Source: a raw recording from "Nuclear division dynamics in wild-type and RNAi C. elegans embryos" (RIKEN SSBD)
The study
A collection of 3D time-lapse recordings of early C. elegans embryos, either wild type or with one gene silenced by RNAi, made to measure nuclear division dynamics. The record also lists wild-type (N2) embryos filmed in the same way.

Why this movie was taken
It is one recording of many, here an embryo after RNAi of cco-2 (Y111B2D.h). It was not selected for what it shows and may be uneventful. Imaging is label-free DIC, so there is no fluorescent marker and grey levels are optical contrast. The six panels, in reading order, are six focal planes of the same embryo, 3.5 µm apart; a nucleus can pass from one panel to the next. Scale 0.158 µm per pixel. There are 180 frames, 40 s apart, from 0 to 119.3 min; time since fertilisation is not recorded, and anterior is not marked. Frames were shrunk and divided by their median brightness, so overall brightness changes over time cannot be interpreted. 22 frames are missing and appear black. RNAi method and timing are not given.

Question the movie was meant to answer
In an embryo with cco-2 silenced, when and where do nuclei divide, and does this differ from wild type?

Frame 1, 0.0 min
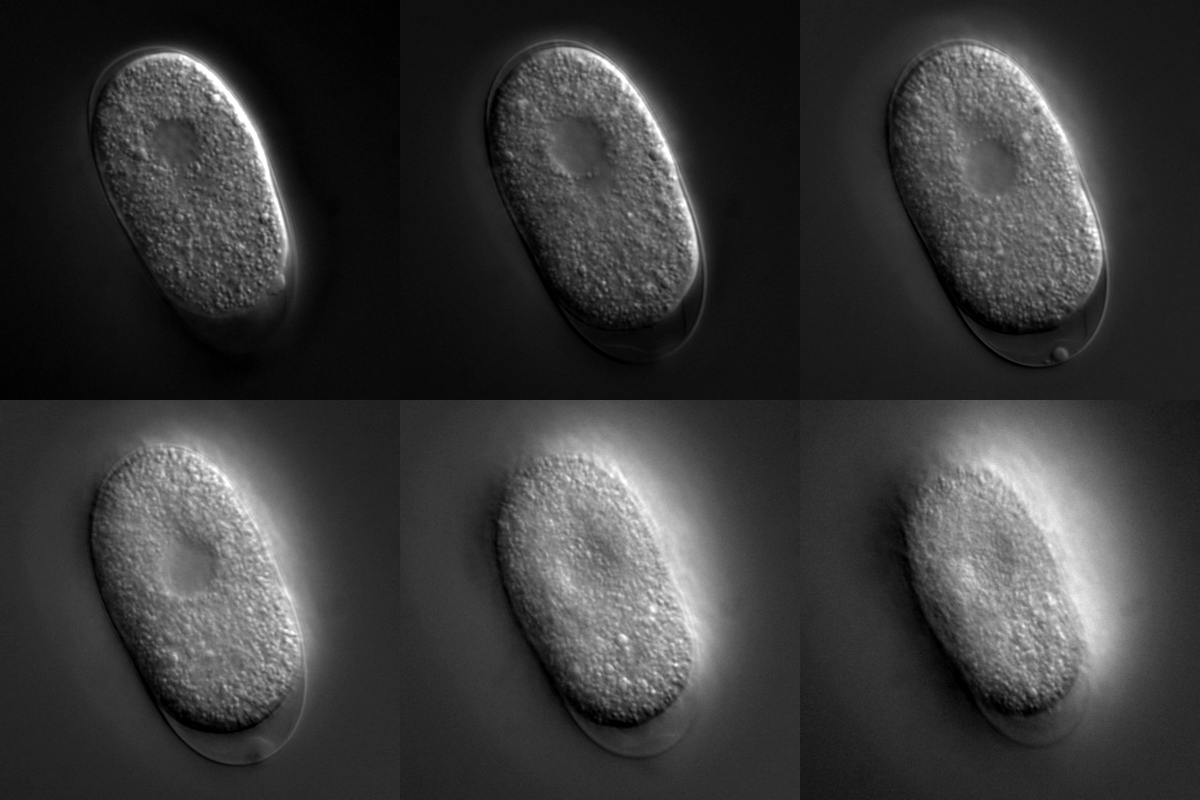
This is a one-cell C. elegans embryo inside its eggshell, its cytoplasm packed with yolk granules and other organelles that give the coarse DIC texture. Nuclei exclude these granules and so appear as smooth discs. In normal zygotes, the maternal pronucleus migrates to the paternal one in the posterior half, the joined pair and its centrosomes move to the centre and rotate, and a spindle then forms and shifts posteriorly, dividing the zygote into a larger AB and a smaller P1.

cco-2 encodes a cytochrome c oxidase subunit, the terminal electron-transport complex in mitochondria. Silencing it could limit ATP supply and slow the division cycles; the effectiveness of the RNAi here is unknown.

The zygote has not yet divided: there is no furrow, and one smooth nuclear region lies off-centre. That region spans about four planes, roughly 10 µm, and its centre shifts between the upper and the deeper planes, so it is probably two apposed pronuclei stacked along the viewing axis rather than one nucleus. A small round body, probably a polar body, sits in the gap at the opposite end. Since polar bodies usually mark the anterior, the pronuclei have probably met in the posterior half and are not yet fully centred.

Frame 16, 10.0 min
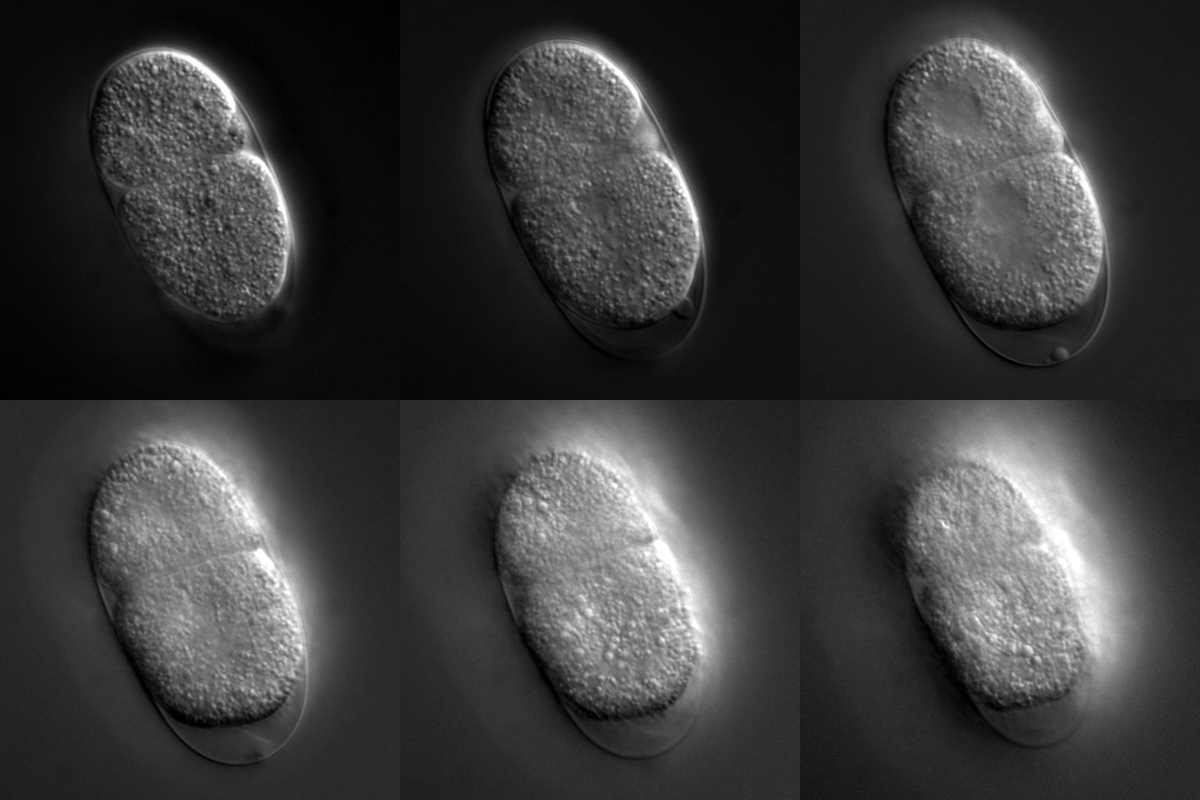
The zygote completes its first mitosis and cytokinesis, yielding two unequal cells. The nuclear complex moves to the centre by 1.3 min, and by 3.3 min its smooth disc has largely dissolved, as expected when the nuclear envelopes break down and granules mix in. By 5.3 min a granule-poor zone stretches along the long axis, the mark of a spindle, probably in anaphase. A furrow is visible by 6.7 min and deepens more from one side; presumably an actomyosin ring is constricting unevenly, which is common in normal zygotes. By 10.0 min a boundary crosses the middle planes.

The cell beside the polar body is the larger, so it is probably AB and its sister P1, which supports the earlier anterior assignment. Each has a smooth area, clearer in AB, where a nucleus is probably reforming.

Envelope breakdown to furrowing takes roughly 3–5 min, similar to normal embryos, so cco-2 RNAi has not obviously impaired this division.

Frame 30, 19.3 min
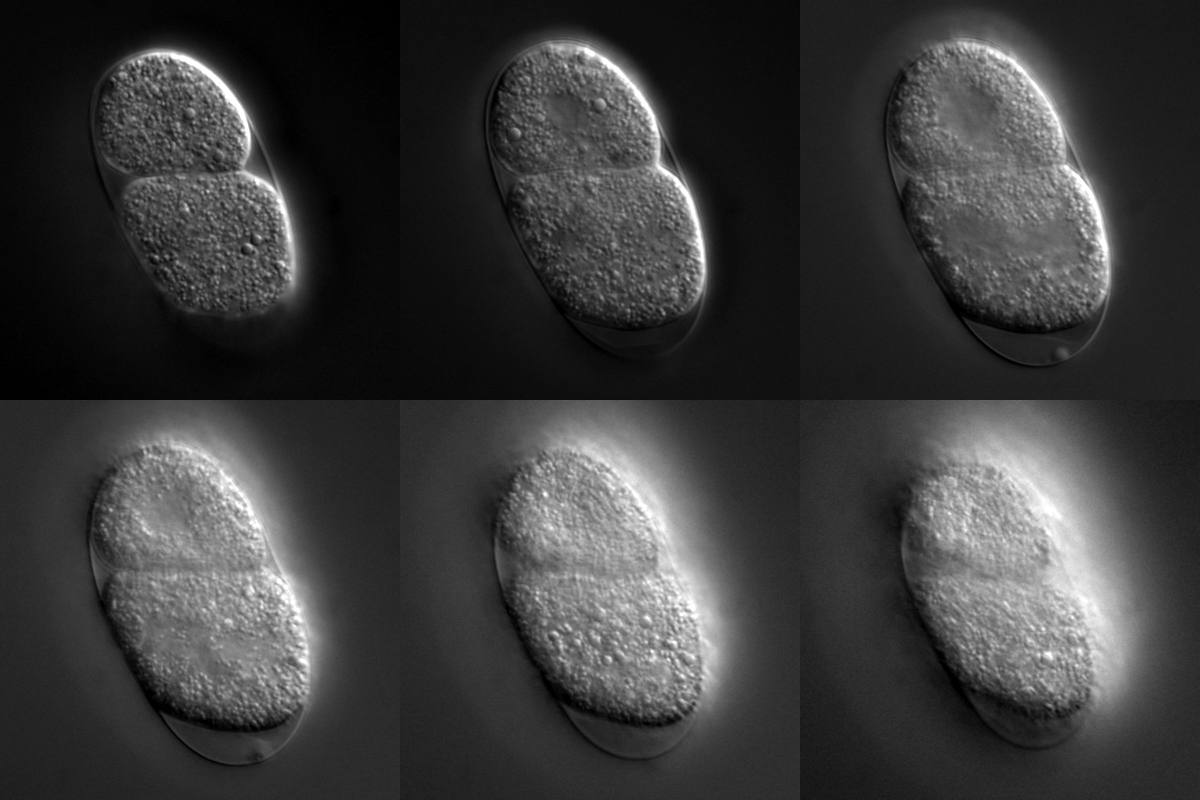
AB has entered its second mitosis ahead of P1. Both cells first pass through interphase: their nuclei become clear, granule-free discs by 13–15 min, and the cells round up, deepening the cleft between them. AB's nucleus is still a disc at 16.0 min but has lost its outline by about 17.3 min, and by 19.3 min a granule-poor band crosses the cell at right angles to the embryo's long axis. AB's nuclear envelope has therefore broken down and a transverse spindle has formed, probably now near anaphase, though no furrow is visible. AB has also widened and flattened against P1.

P1's nucleus, at first toward the posterior side, now lies nearer the cell's centre and is less sharply bounded; P1 is probably in prophase. In normal embryos AB also leads by about two minutes, through more mitotic activators such as PLK-1 and a stronger replication checkpoint delay in P1.

The 13–14 min between P0's and AB's envelope breakdown gives no clear sign of cco-2 slowing.

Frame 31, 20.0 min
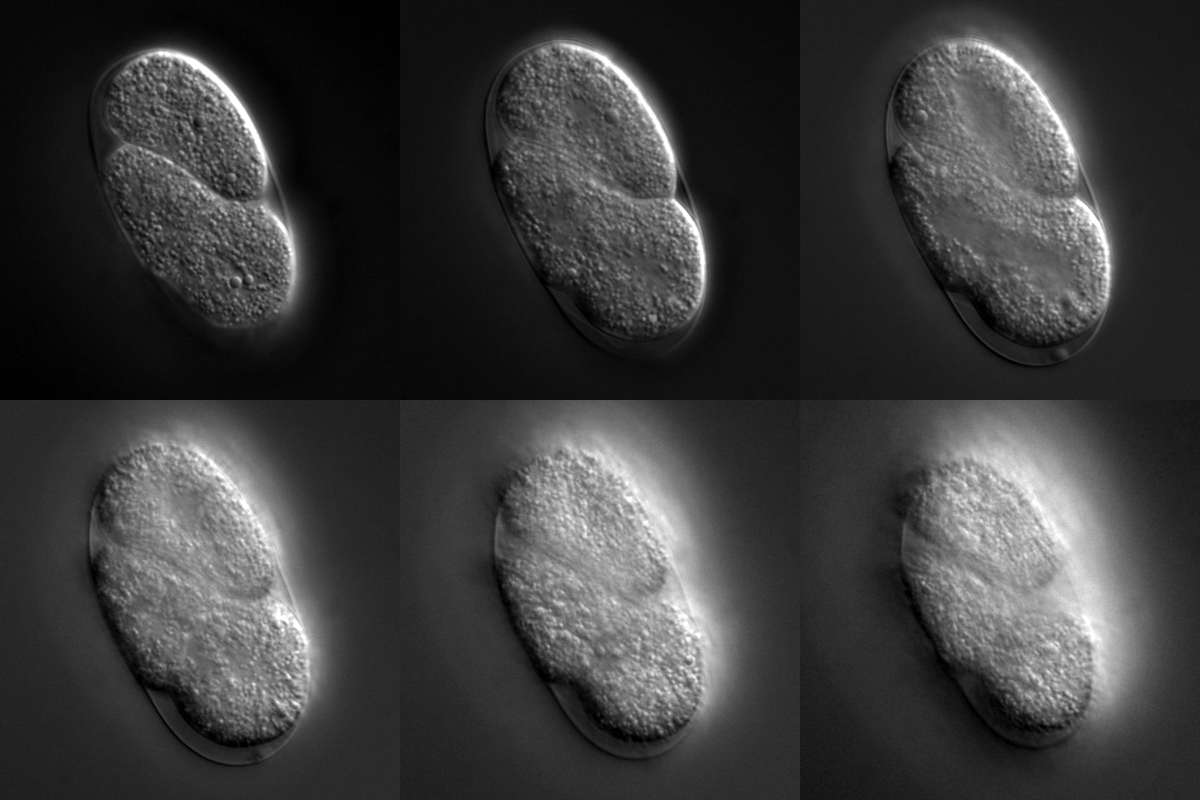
AB is now in anaphase and beginning to divide, and in just 40 s its elongation has skewed the whole embryo. The granule-poor band, transverse at 19.3 min, now runs obliquely, and AB has lengthened with it: one end pushes posteriorly along one flank while P1 slides anteriorly along the other, tilting their flat boundary. An elongating spindle cannot fit across the narrow eggshell, so it probably turns as the cell is squeezed, as in normal embryos. A notch has opened in AB's free anterior surface, between the two ends of the band, consistent with the start of a one-sided furrow.

If the skew holds, the displaced end will become ABp and the end near the polar body ABa. ABp's flank would then be dorsal, by the normal body plan.

P1's clear zone is longer and more diffuse, suggesting its nuclear envelope is breaking down; no P1 furrow is visible. AB's progress still shows no obvious cco-2 defect.

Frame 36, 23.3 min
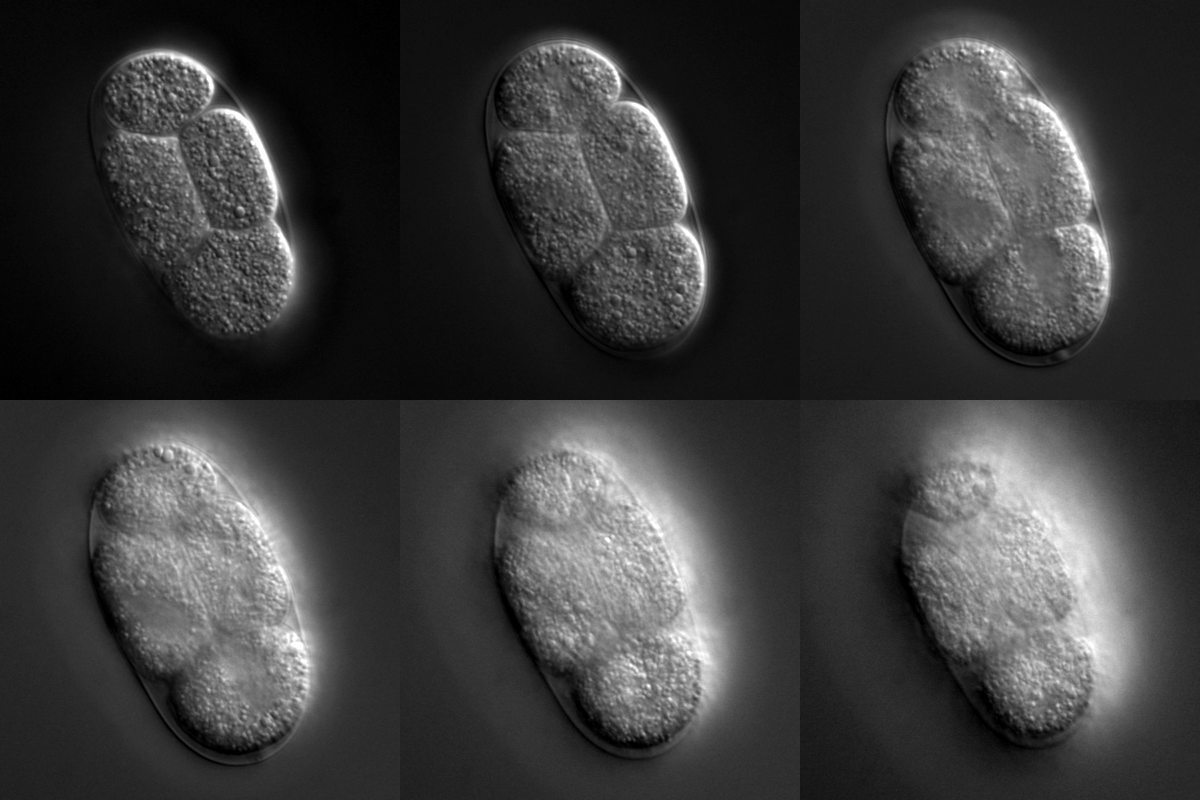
AB and then P1 complete division, turning the two-cell embryo into four. AB's anterior notch deepens into a furrow that crosses the upper plane by 20.7 min, and a boundary separates ABa from ABp by 22.0 min. P1, then still undivided, has a granule-poor spindle region stretched along the embryo's long axis; by 22.7 min it has cleaved into a smaller posterior P2 and larger EMS. P1 was therefore probably already past envelope breakdown at 20.0 min, rather than just entering it.

The skew has held: ABp lies along one flank, EMS along the other, making them dorsal and ventral. ABp and EMS both touch P2, while ABa is kept away. In normal embryos, this lets P2 signal to ABp through Notch and to EMS through Wnt.

A smooth disc in ABp at 23.3 min is probably a reforming nucleus; clear areas in ABa, EMS and P2 are less defined. The roughly two-minute AB–P1 furrowing lag resembles wild type, with no obvious cco-2 defect yet.

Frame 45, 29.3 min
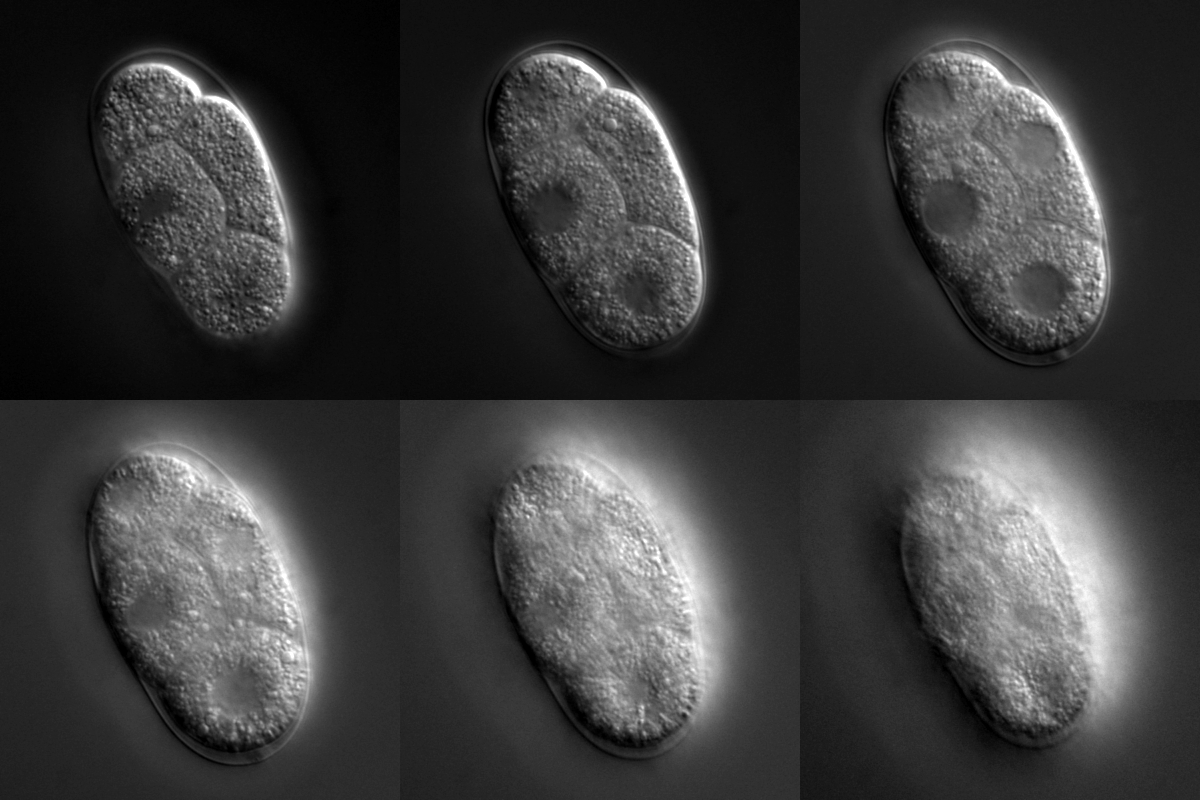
All four cells are now in interphase and have rebuilt their nuclei. ABa shows a distinct disc by 25.3 min and ABp a well-defined one by 26.7 min. EMS and P2 have fainter clear zones that become distinct discs by 29.3 min. This order fits AB's earlier division. The nuclear envelopes have probably closed around the decondensing chromosomes, with nuclear import then swelling the nuclei and pushing yolk granules aside. The AB nuclei look larger and sharper, but differences in depth may contribute. DNA replication is probably under way or finished, though DIC cannot show it.

The cells also pack together more closely. P2 stays rounded until 28.0 min, then flattens against EMS and ABp by 29.3 min, making the cleft with EMS shallower. Cortical tension has probably eased after cytokinesis, letting adhesion widen the contacts. ABp bulges toward EMS, and the dorsal–ventral arrangement holds.

No cell has begun another division, and this recovery shows no obvious cco-2 delay.

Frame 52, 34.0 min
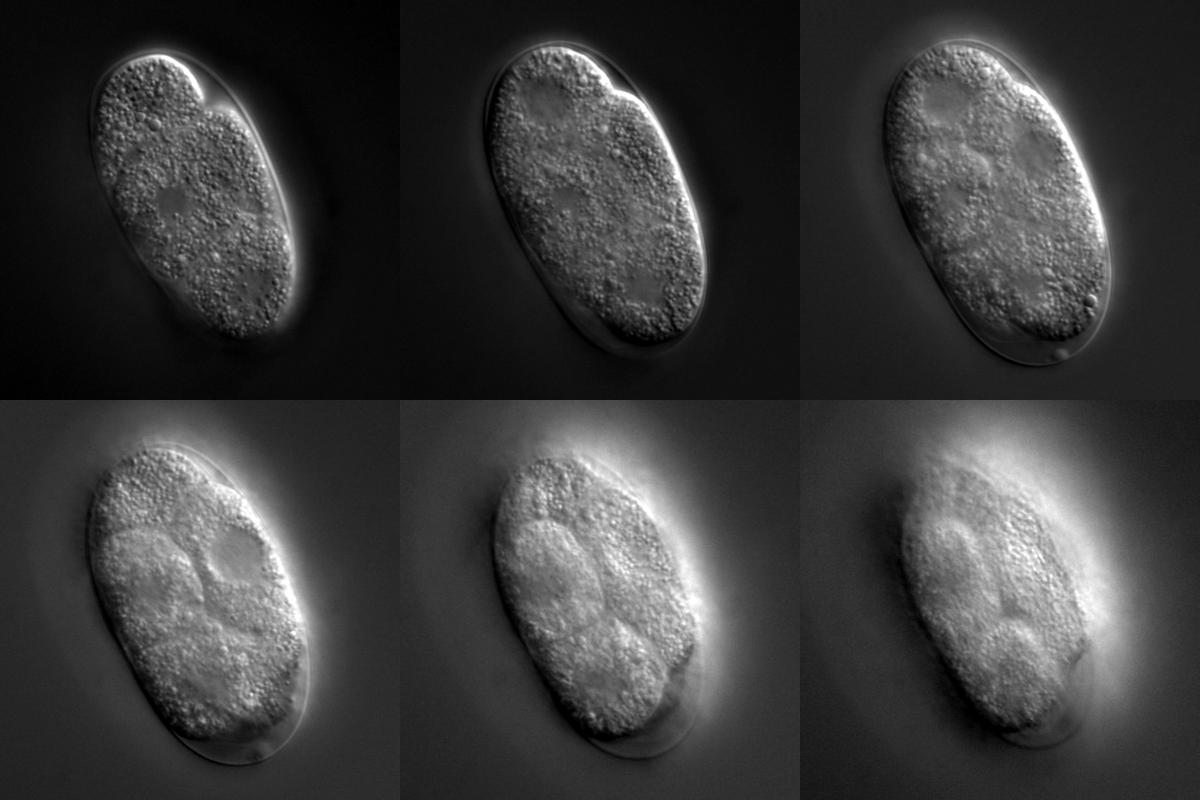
ABa and ABp enter mitosis together while EMS and P2 remain in interphase. The two AB nuclei are crisp discs until 30.7 min, become smaller and irregular by 32.0–32.7 min, and leave only small granule-poor patches by 33.3 min, so their envelopes have probably broken down. EMS and P2 still have broad clear nuclei at 34.0 min. This AB-first order matches wild type, and roughly 13–17 min since AB's own breakdown shows no obvious cco-2 slowing.

Between 33.3 and 34.0 min the embryo abruptly changes shape. ABa and ABp present sharp, rounded outlines in the deepest planes, ABa pulls away from part of the anterior eggshell, and the EMS nucleus comes into sharper focus deeper. The AB cells are probably lengthening in anaphase along the viewing axis, the usual left–right direction, with their small clear patches perhaps spindle poles seen end-on. Rotation of the embryo or a focus shift could contribute; no AB furrow is clear yet.

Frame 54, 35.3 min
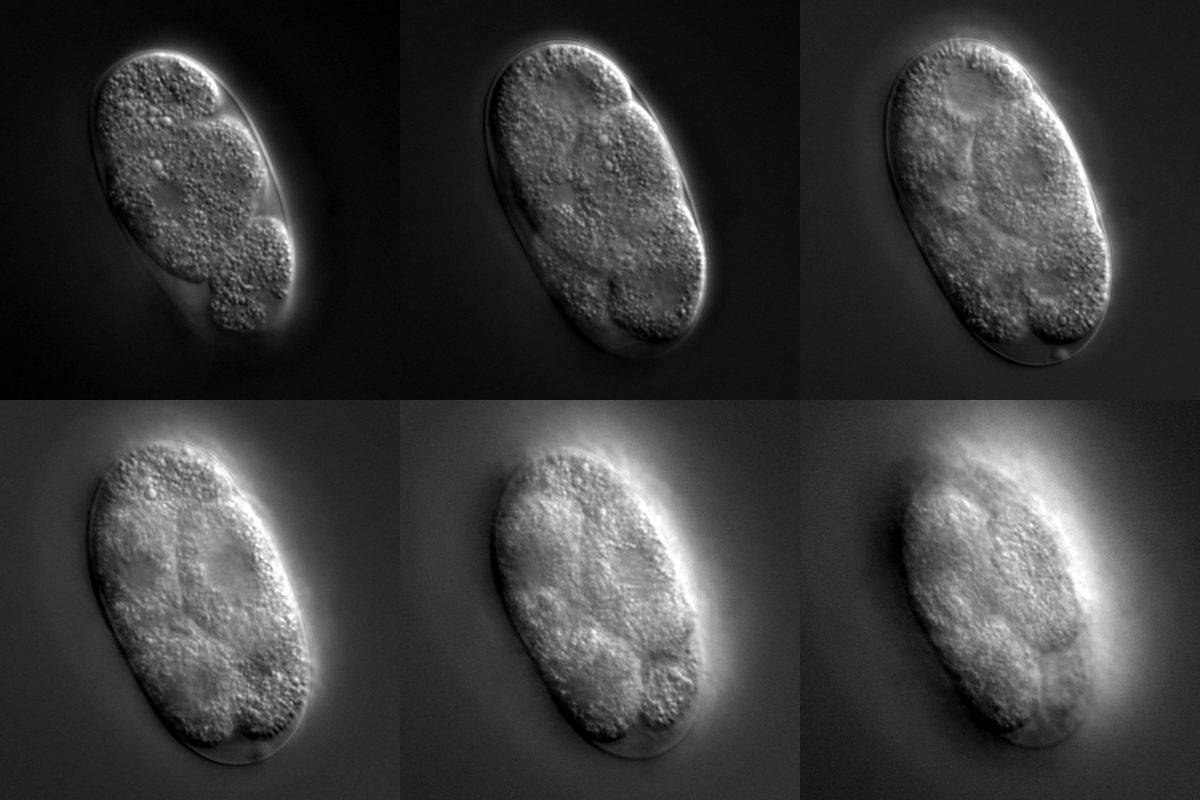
ABa is cleaving, and ABp is probably doing the same, with daughters separating mainly along the viewing axis. This supports the earlier reading of a left–right division. At 34.7 min a notch opens in ABa's free anterior surface, and by 35.3 min a deep cleft separates a deeper, more dorsal daughter from a shallower one displaced toward EMS. ABp's deep portion is now bounded by a long, straighter contact with EMS, and granular cytoplasm with a small clear patch remains in the upper planes, but its furrow is not directly visible. The sideways offset suggests the AB spindles tilted as they elongated; in normal embryos cortical flows produce a chiral skew here, though handedness cannot be judged from these planes.

EMS is probably entering mitosis next: its nucleus, still a crisp disc at 34.7 min, is diffuse at 35.3 min, although shifting depth could contribute. P2 retains a clear nuclear area. This AB, then EMS, then P2 order resembles wild type, with no obvious cco-2 delay.

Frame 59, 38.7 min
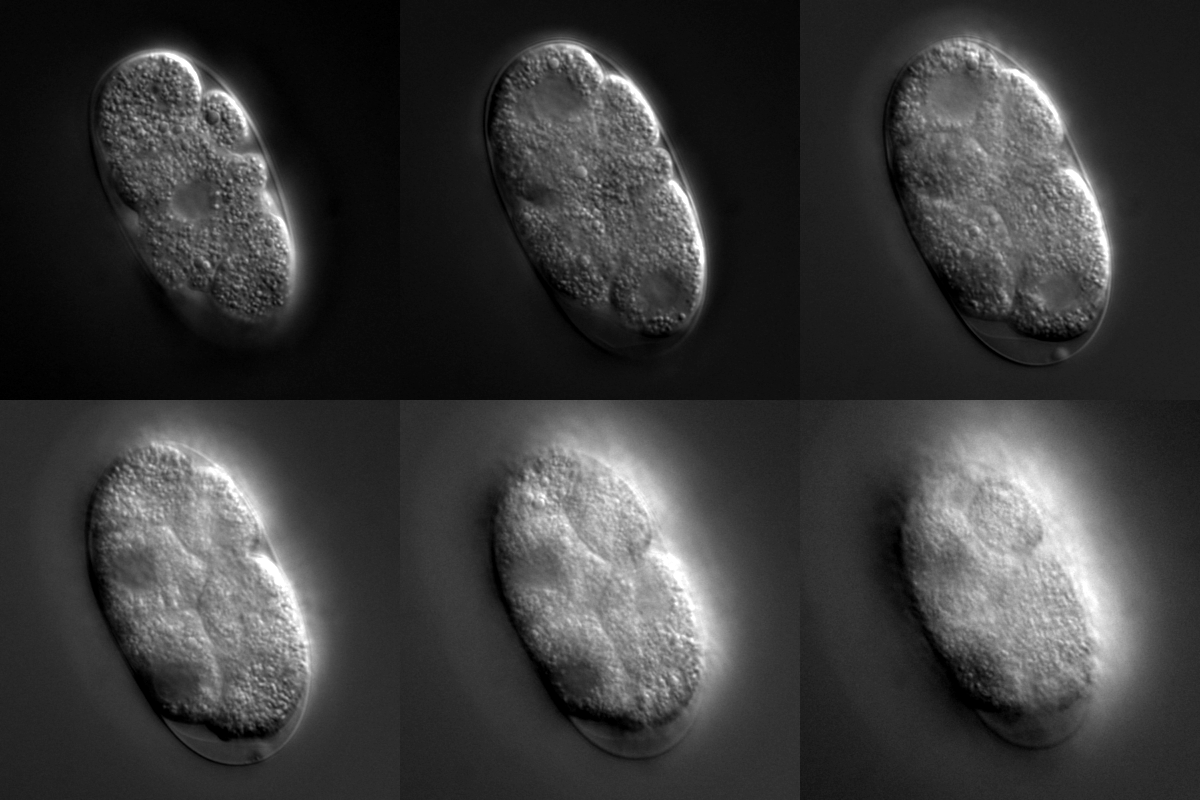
EMS has now divided along the anterior–posterior axis, giving a posterior daughter against P2, presumably E, and an anterior one, presumably MS. Its nuclear disc is gone by 36.7 min and a granule-poor zone stretches lengthwise, which supports the earlier reading of mitotic entry. EMS then elongates, pushing anteriorly past the deep ABa daughter; a ventral notch opens at 38.0 min, and by 38.7 min a deep furrow sets off a rounded posterior cell. In normal embryos, Wnt and Src signals from P2 align this spindle and bias the neighbouring daughter toward endoderm; the contact and axis here fit that, but fate is not visible.

The AB daughters are rebuilding nuclei: smooth discs sharpen in the shallow ABp and ABa daughters, with vaguer clear areas in deeper cells, so ABp too has probably finished dividing. P2 still has an intact nucleus, making probably seven cells. EMS furrows about three minutes after ABa, roughly as in wild type, without obvious cco-2 slowing.

